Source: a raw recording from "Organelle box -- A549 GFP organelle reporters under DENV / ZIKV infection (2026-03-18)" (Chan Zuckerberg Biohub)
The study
Live A549 human lung adenocarcinoma cells, each well carrying one GFP-tagged organelle marker, were imaged in 3D every 6 h on a spinning-disk confocal, either uninfected or after adding dengue or Zika virus. The collection compares organelles across these conditions. With this marker there are 8 Zika fields (well D3), 8 dengue fields (C3) and 5 uninfected fields (B3), shown with the same layout and fixed contrast.

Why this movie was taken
It is one Zika field, not chosen for what it shows, and may be uneventful. Left: GFP-tagged VPS35 (retromer/endosomes), a maximum projection that may not span the cells' whole depth, gamma 0.7; the brightest parts can saturate. Right: label-free phase of the same field, one plane. Four frames, at 0, 6, 12 and 18 h after the first; 0.353 µm per pixel. Filming began a few hours after virus was added (exact time and dose not given). No channel shows which cells are infected. Cells can move, divide or detach unseen between frames. Bleaching, drift and focus are uncorrected. Fields of one well may overlap and are not independent replicates.

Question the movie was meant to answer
Do the VPS35 signal, its distribution, or the cells' shape and number change over 18 h in a Zika-infected well, and if so, how?

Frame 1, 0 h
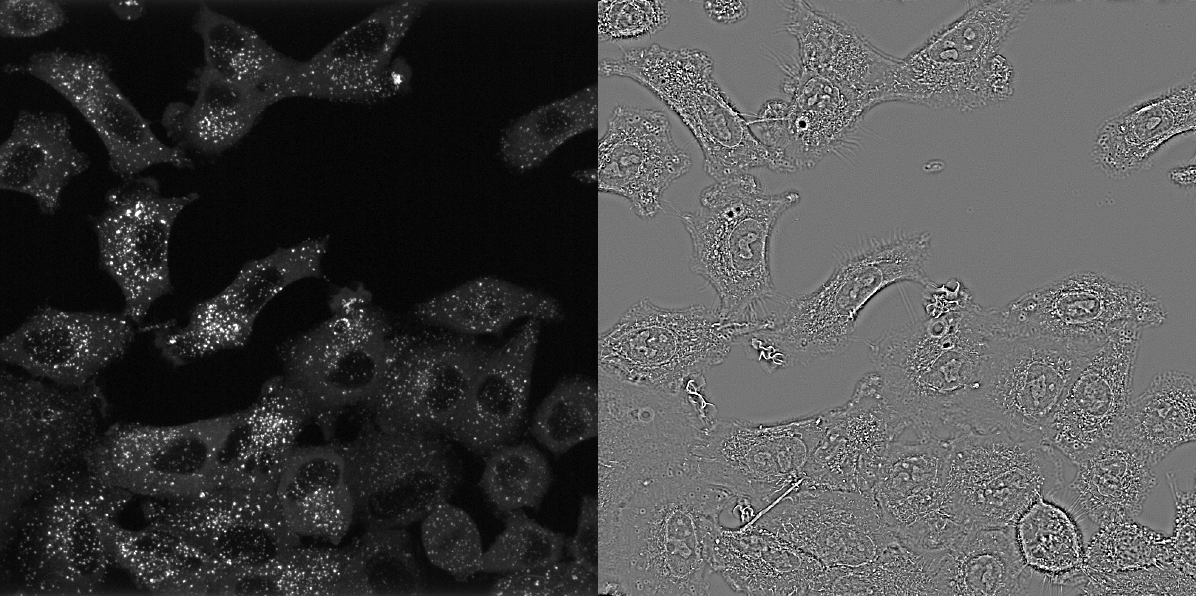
VPS35 is the core subunit of retromer, a complex that assembles from the cytosol onto endosomes and sorts cargo away from lysosomal degradation, sending it back to the Golgi or plasma membrane. The GFP tag therefore shows two pools: bright puncta are retromer-coated endosomes, and the faint haze is mostly unassembled complex in the cytosol, which is excluded from the nuclei. Flaviviruses such as Zika enter through endosomes and then replicate on remodelled ER, so the experiment asks whether infection eventually disturbs this sorting system or the cells themselves. Filming began hours after virus addition, so this is not an uninfected baseline, and no marker identifies infected cells.

At present the endosomal system looks intact. Nearly every cell carries discrete puncta, often gathered on one side of the nucleus, as expected if dynein draws endosomes toward the microtubule-organizing centre. Cells differ widely in punctum brightness and number, probably through variable expression or cell thickness. One cell beside the gap holds a VPS35-lined ring about 5 µm across, perhaps an enlarged endosome. Most cells are spread, with clear nuclei and nucleoli; they form a crowded sheet below and looser, elongated cells with retraction fibres above. One cell in the sheet has rounded up on retraction fibres and is very probably in metaphase: it has no nuclear shadow, and a VPS35-poor band about 4 µm thick crosses its middle, where aligned chromosomes would exclude the protein. Small puncta are scattered through the rest of it, so its endosomes remain retromer-coated but are no longer clustered.

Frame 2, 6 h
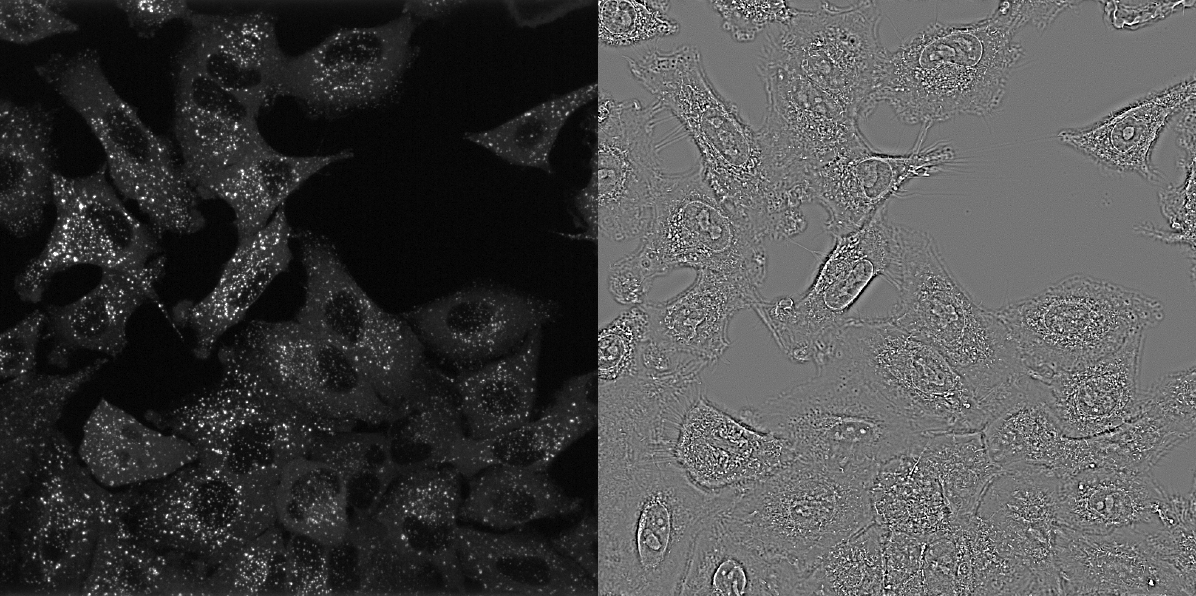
The cells are mainly moving and spreading. Loose cells above have reached new neighbours and the sheet has advanced, so cells now occupy about 69% of the field instead of 60%. A thin process with VPS35 puncta strung along it suggests that endosomes extend into a protrusion or a trailing tail. There is no obvious cell loss, so any infection has not yet produced widespread detachment. The metaphase cell is gone and spread interphase cells fill its place, as expected if it divided, though its daughters cannot be traced.

Retromer remains on endosomes in nearly every cell, many still beside the nucleus. The brightest puncta have thinned out, by about a fifth per cell area, while punctate VPS35 as a whole is only slightly lower (about 8%). Flattening, cell exchange or bleaching could explain this as well as altered endosomal fusion or retromer recruitment. One sheet cell holds haze and puncta in a rounded zone pressed against its nucleus; a cell in the same place already had a juxtanuclear cluster at 0 h.

One compact, angular cell at the sheet's edge has strong diffuse VPS35 and an indistinct nuclear shadow. It still carries puncta and is probably thicker, stacking cytosol over the nucleus in projection; similar cells occur in uninfected wells, so retromer release need not be invoked. Nothing here is specific to Zika.

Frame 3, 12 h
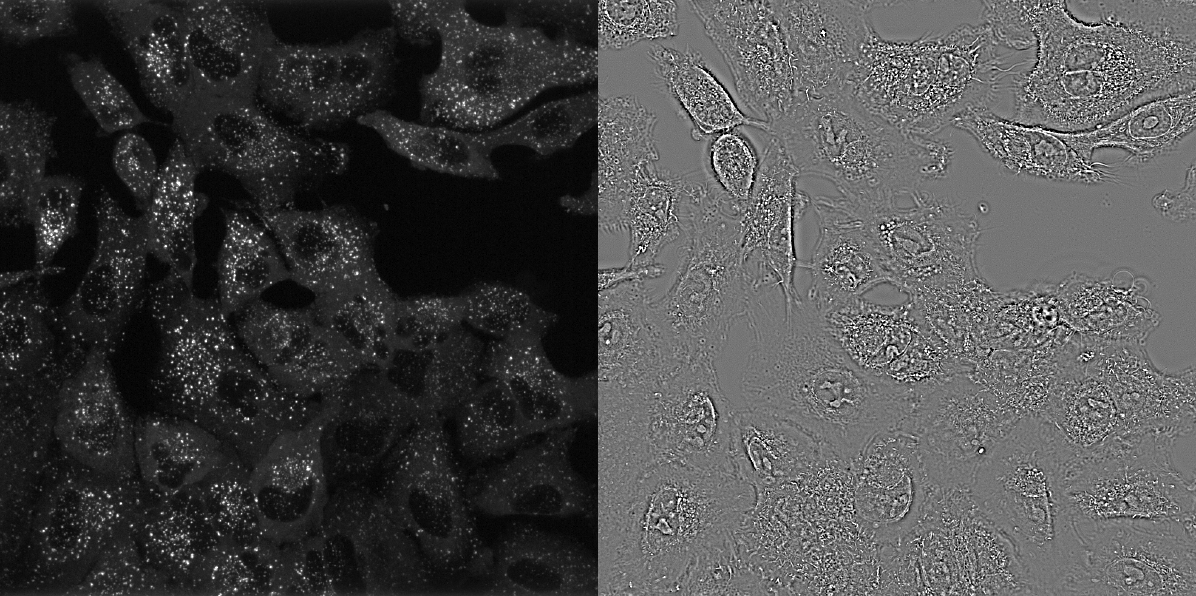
The cells keep migrating and multiplying. The sheet has bridged much of the gap to the looser cells above, cells cover about 82% of the field, and roughly 40 nuclei are visible against fewer than 30 at 0 h, so adhesion and motility remain largely intact and division or inflow has outpaced any loss. A large cell among the loose ones appears to have two nuclei side by side, and two small, sharply bordered cells lie end to end nearby. The pair could be recent daughters, though no division was caught here and contraction is also possible.

Retromer remains on discrete endosomes in most cells, with no field-wide release to the cytosol. The decline has continued gradually: punctate VPS35 per cell area is about a fifth below 0 h and the haze about a tenth. The compact cell with diffuse VPS35 cannot be followed with confidence.

More suggestive, a few sheet cells show VPS35 haze and puncta in a rounded zone beside an indented or crescent-shaped nucleus. In an astrocytoma line, Zika gathers the ER into a juxtanuclear mass around the centrosome and bends the nucleus into a bean shape, in 23% of infected cells by 12 h after infection and 79% by 24 h (PMC8699624), so infection is a possible cause. But one of these cells sits where a juxtanuclear cluster already lay at 0 and 6 h, so the cluster itself may be an ordinary centrosomal one, with the nuclear bending the newer feature. A dense, vesicle-like body and small blebs at the sheet edge may mark local stress or debris, not widespread death.

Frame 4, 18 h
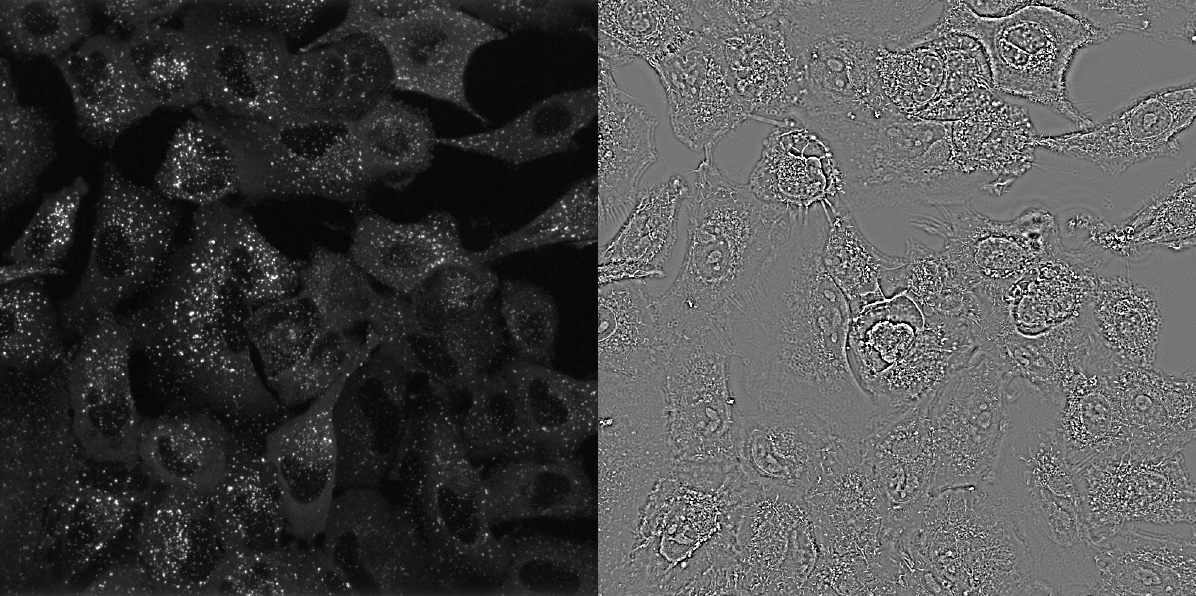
Several cells are now contracting or thickening locally, while most stay spread and motile. One cell above the sheet has drawn in to a compact shape on retraction fibres, another has a scalloped margin, and a third, with concave edges, shows strong diffuse VPS35 over a faint nuclear shadow, probably because it has thickened. In phase, a few cells show sharp, irregular contours around the nuclear region. These contours have roughly doubled since 12 h, and they rise likewise in two other Zika fields but not in three uninfected ones, so crowding alone is a weaker explanation. In two sheet cells they coincide with VPS35 haze and puncta gathered in a central zone with a dimmer surround. Zika's remodelled ER could crowd endosomes this way, but overlapping cells, one cell engulfing another or membrane folding could too. In other work, A549 cells begin to round about 24 h after Zika infection (PMC9431523), which could be near this time.

The juxtanuclear pattern persists: where two of the 12 h cells lay, one nucleus is still curved round a zone of haze and puncta, and the other is broad with a flattened upper edge capped by its cluster.

Retromer remains on discrete endosomes, with no field-wide release or obvious cell loss; about 40 nuclei are still visible. Punctate VPS35 per cell area is now about 27% below 0 h, a larger fall than the haze (about 13%). Bleaching, dilution by growth or weaker retromer recruitment could each contribute, and this well alone cannot attribute the change to Zika.

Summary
Retromer, with VPS35 at its core, assembles from the cytosol onto endosomes and rescues cargo from lysosomal degradation. The GFP puncta therefore mark retromer-coated endosomes, and the haze is mostly cytosolic complex. At 0 h nearly every cell carries puncta, often clustered beside the nucleus; the cells form a crowded sheet below looser, elongated cells, and one sheet cell is very probably in metaphase. By 6 h the cells have migrated and spread, the brightest puncta are thinning out, and one compact sheet-edge cell has strong diffuse VPS35. By 12 h new contacts bridge much of the gap, more nuclei are visible, and a few sheet cells show a rounded VPS35 zone beside an indented nucleus. By 18 h one cell has contracted on retraction fibres, and several show sharp, irregular phase contours around the nuclear region. Most cells remain spread and retain punctate retromer. Growth and motility explain the filling of the field; the late contours and the slow loss of punctate signal are the better candidates for a viral effect, still unproven.

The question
Yes, modestly. VPS35 stays on discrete endosomes in all four frames, with no abrupt release to the cytosol, but punctate signal per cell area falls steadily, by about 8, 19 and 27% at 6, 12 and 18 h, while the haze falls about 13% and the punctate share of the signal slips from 32 to 27%. Two other Zika fields lose 13 and 20% of punctate signal per area by 18 h; three uninfected fields change by −14, −3 and +9%, so the ranges touch. The punctate share falls by 2 to 4 points in the Zika fields and hardly falls or rises in the uninfected ones. Distribution changes only locally, in the juxtanuclear zones. Cells cover 60, 69, 82 and 86% of the field, much as in uninfected fields, and visible nuclei rise from just under 30 to about 40, by a rough eye count; average area per nucleus therefore changes little. Shape changes mainly at 18 h, when a few cells contract or gain irregular contours. With one well per condition, no infection marker, display-scaled intensities and uninfected frames missing at 6 h, none of this can be attributed to Zika.

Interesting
1. Some cells gather VPS35 haze and puncta beside bent nuclei (12 h, persisting at 18 h). This matches the position of Zika's juxtanuclear ER compartment, which forms around the centrosome and makes the nucleus bean-shaped (PMC8699624), but one such cell site already had a juxtanuclear cluster at 0 h, and uninfected cells also cluster endosomes beside the nucleus, mostly an oval one. In another Zika field, clusters beside cupped nuclei are already present in the first frame. Confidence is good for the pattern and low to moderate for the cause. Staining for viral double-stranded RNA or NS3, an ER marker and the centrosome would discriminate.

2. Sharp phase contours surround the nuclear region in several cells at 18 h, with a dimmer VPS35 surround in two. They rise from 12 to 18 h in all three Zika fields examined and in none of three uninfected ones. Engulfment, overlap, membrane folding, vacuolation or early virus-induced rounding could produce them. I am confident that they appear, moderately that infection contributes, and not of what they are. Membrane-labelled 3D stacks every few minutes, with an infection marker, would show how they form.

3. Punctate VPS35 declines faster than its haze. Weaker retromer recruitment, dilution as cells grow or bleaching are possible; the smaller average decline in uninfected fields argues only weakly against bleaching, since their light dose may differ. Confidence in the decline is good, in its cause low. Linear intensities from all fields, with Rab7, which helps recruit retromer, imaged alongside, would test it. The compact 6 h cell with diffuse VPS35 is less telling, because similar cells occur uninfected.

